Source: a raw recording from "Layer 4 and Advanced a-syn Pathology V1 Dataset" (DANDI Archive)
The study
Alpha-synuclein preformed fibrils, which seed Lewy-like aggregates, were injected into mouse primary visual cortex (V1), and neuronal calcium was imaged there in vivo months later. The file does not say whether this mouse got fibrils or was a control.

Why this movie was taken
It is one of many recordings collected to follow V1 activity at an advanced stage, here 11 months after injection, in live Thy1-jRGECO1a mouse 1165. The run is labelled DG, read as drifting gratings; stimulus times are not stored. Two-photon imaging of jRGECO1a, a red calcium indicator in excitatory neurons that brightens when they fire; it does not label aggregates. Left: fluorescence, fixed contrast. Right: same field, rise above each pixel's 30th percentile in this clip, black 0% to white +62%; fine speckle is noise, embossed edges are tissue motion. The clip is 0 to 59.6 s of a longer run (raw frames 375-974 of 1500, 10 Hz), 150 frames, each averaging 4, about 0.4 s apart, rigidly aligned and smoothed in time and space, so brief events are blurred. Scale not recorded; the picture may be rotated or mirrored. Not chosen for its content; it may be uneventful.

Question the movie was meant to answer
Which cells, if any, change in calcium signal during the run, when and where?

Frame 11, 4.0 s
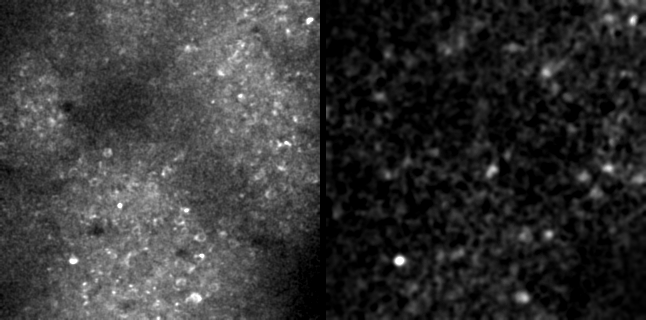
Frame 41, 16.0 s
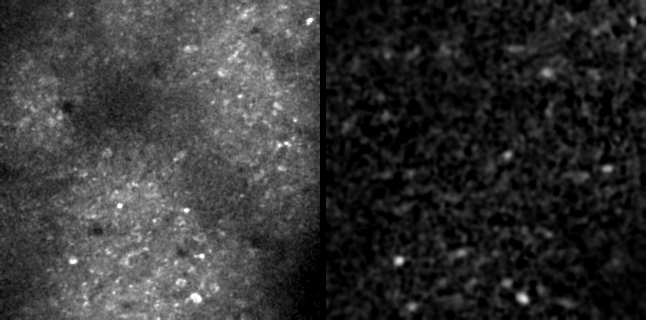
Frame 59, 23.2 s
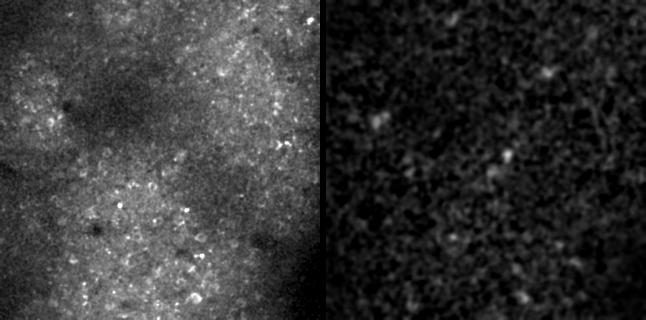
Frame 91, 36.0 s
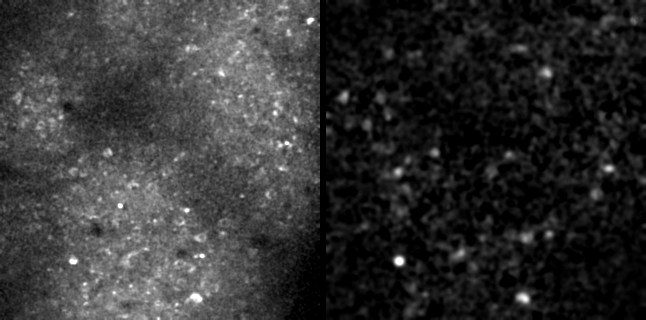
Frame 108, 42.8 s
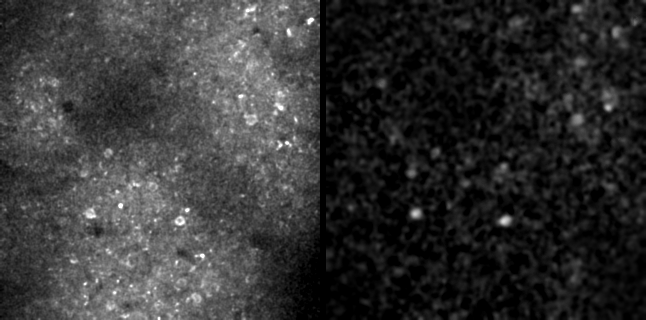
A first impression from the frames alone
The pattern of active cells seems to repeat every eight cycles, about 32 s, as if a fixed eight-item stimulus list were looping. Seen: the bright low cell is strong near 3.4, 15.6, 28, 35.4, 48 and 59.6 s. Counting shared cycles from the 3.6 s peak, these are cycles 0, 3, 6, 8, 11 and 14, so the last three repeat the first three after eight cycles (gaps of about 32.0, 32.4 and 31.6 s). Other frames about 32 s apart also share sources. At 4.0 and 36.0 s the compact lower-left source, the bright low cell, the upper-right source and three right-half sources recur. At 11.6 and 44.0 s a source at the extreme right edge and two central ones recur. One right-half source recurs at 16.8 and 49.2 s, one lower-right neighbour at 20.4 and 52.4 s, and a left spot plus the vessel-side cell (weak first) at 6.8 and 38.8 s. Inference: a fixed order of eight gratings, about 4 s each, would do this and could let tuning be recovered without a stimulus log. Against: the opening pair (1.2 s) does not return near 33 s, the right-edge group at 34.0 s has no counterpart near 2 s, and I found the matches by eye. Only one full repeat fits in the clip.

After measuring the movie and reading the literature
Cortical activity pattern partly returns after 32 seconds
In one minute-long mouse visual-cortex movie with no stimulus log, the pattern of active cells is more alike than expected eight four-second cycles apart, as a looping list of eight images would give, but only four of seven cycle pairs match and other runs agree weakly.

The tests that would decide this, a stimulus script and the full 1500 frames, were not available, and replication in the other four grating runs is weak.

Neurons in visual cortex answer preferred gratings, so a short list shown in a loop should bring the same ensemble back once per loop. The first reader thought active cells recurred every eight 4 s cycles.

The 4 s rhythm is real. Counted from run start, its phase agrees within 0.3 s in 4 of 5 grating runs, which suggests stimuli started with the recording; run 501 disagrees.

I took 150 automatic sources, removed each one's average cycle and compared population patterns. In the main movie lag 8 stands out (r 0.08-0.13, p 0.004, family-wise 0.04). It survives dropping the named sources, motion and field-mean regression and autocorrelated surrogates (family-wise 0.010-0.045). An earlier, probably over-conservative surrogate did not pass. Lag 8 is the best of lags 4-8 in 71 of 150 sources, against 40 expected (p 0.00025). Yet only 4 of 7 cycles match their partner, the upper half of the field shows little, and 0 of 4 named sources pass alone. Two of the reader's three bright-cell pairs fail as population matches.

Elsewhere, with slow drift removed, lag 8 is best of lags 4-11 in 508 and 523, but not in 512, 501 or the spontaneous run. In 508 a shorter lag, 2, is stronger. Pooling the four runs without the discovery movie gives p 0.002-0.027 with 3-cycle drift removal, 0.03-0.27 with 5-cycle and 0.10-0.43 with none; autocorrelated surrogates give 0.04-0.06 and 0.42-0.45. Lag 10 is often as high. Simulated loops of 20% variance would often, but not always, be seen.

Frame averaging and smoothing act over about a second and cannot make a 32 s repeat. The excerpt can mislead, since it holds one full repeat, and the lag was picked by eye in this movie. A slow arousal rhythm fits poorly, as neighbouring lags are not raised. I give a fixed eight-item loop 50% and chance about 35%. A simple 45-degree rotation is disfavoured because lag 4 is not raised. Items, order and gratings are inferred, and nothing here bears on alpha-synuclein.

The record has no protocol and no source paper was found. Fixed-order gratings are ordinary practice (PMC8397766), and eight-direction tuning in this mouse line is published (PMC6181368). The biology is expected; what is left is a practical, unproven hint about an unlogged stimulus list.

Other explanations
(a) Chance, or chance plus drift handling, about 35%: 6-7 pairs per clip, four carrying the effect, lag first noticed by eye in this same movie, so its p values are not independent of the hypothesis. Against: main family-wise p 0.002-0.045 in the better-calibrated tests.
(b) Slow arousal or movement rhythm near 0.03 Hz, about 8%: should give a broad peak; lags 7 and 9 are not raised, and motion and field-mean regression do not remove it. Pupil or running was not recorded.
(c) Another list length, partial repeat or random order with coincidental matches, about 5%: block-random order predicts no fixed lag. Lags 3 and 11 were also raised in one analysis; lag 10 competes in other runs.
(d) Motion or processing artefact, about 2%. Could averaging or excerpting make it? Averaging 4 raw frames and 1-2-1 smoothing act over about 1 s and cannot create a 32 s repeat; no consecutive frames are identical; the baseline is one fixed value per pixel. The excerpt (59.6 s of 150 s) limits the test to one full repeat and can make chance look like a loop. Choosing sources by their brightest frames in the same clip is not lag-specific and was held fixed under shuffling.

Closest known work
Nearest: PMC8397766 (opened, passages): mouse V1 two-photon, 12 grating directions in order, 2 s plus 4 s gray, 8 repeats. Same: fixed looping list, repeatable responses. Differs: 12 items, 6 s each, known log, GCaMP6s.
PMC6181368 (opened, passages): Thy1-jRGECO1a V1 cells tuned to 8 grating directions. Differs: anaesthetised, known stimuli.
PMC8643497 (opened, passages): cortical imaging after striatal fibrils; the matches to my visual search words were only references.
PMC12058711 (opened, passages): weaker visual fMRI responses in alpha-synuclein mice; no cell-level sequence.
PMC11733020 (abstract only): motor cortex hyperexcitability after fibrils.
Left as new: only a partial, unproven inference of list length in a recording without a log.

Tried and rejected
Aligning fields of 509, 508 and 512 to compare the same cells: best match r <0.1, different fields. Four named sources alone: 0 of 4 pass. Cross-run stimulus-index matching: inconsistent between mice. 20 s drift removal biases lags (spontaneous run z8 about 1.0, p 0.13-0.15), so it was replaced by removal applied after shuffling (spontaneous z8 -0.4 to 0.1). Low-dimensional AR surrogates, probably over-conservative, replaced by a check. Lag 4 as a sign of opposite directions: not raised. Power: an injected loop carrying 20% of variance was detected in about 50-87% of simulations and one carrying 10% in about 17-47%, so negative runs do not exclude a weak loop.

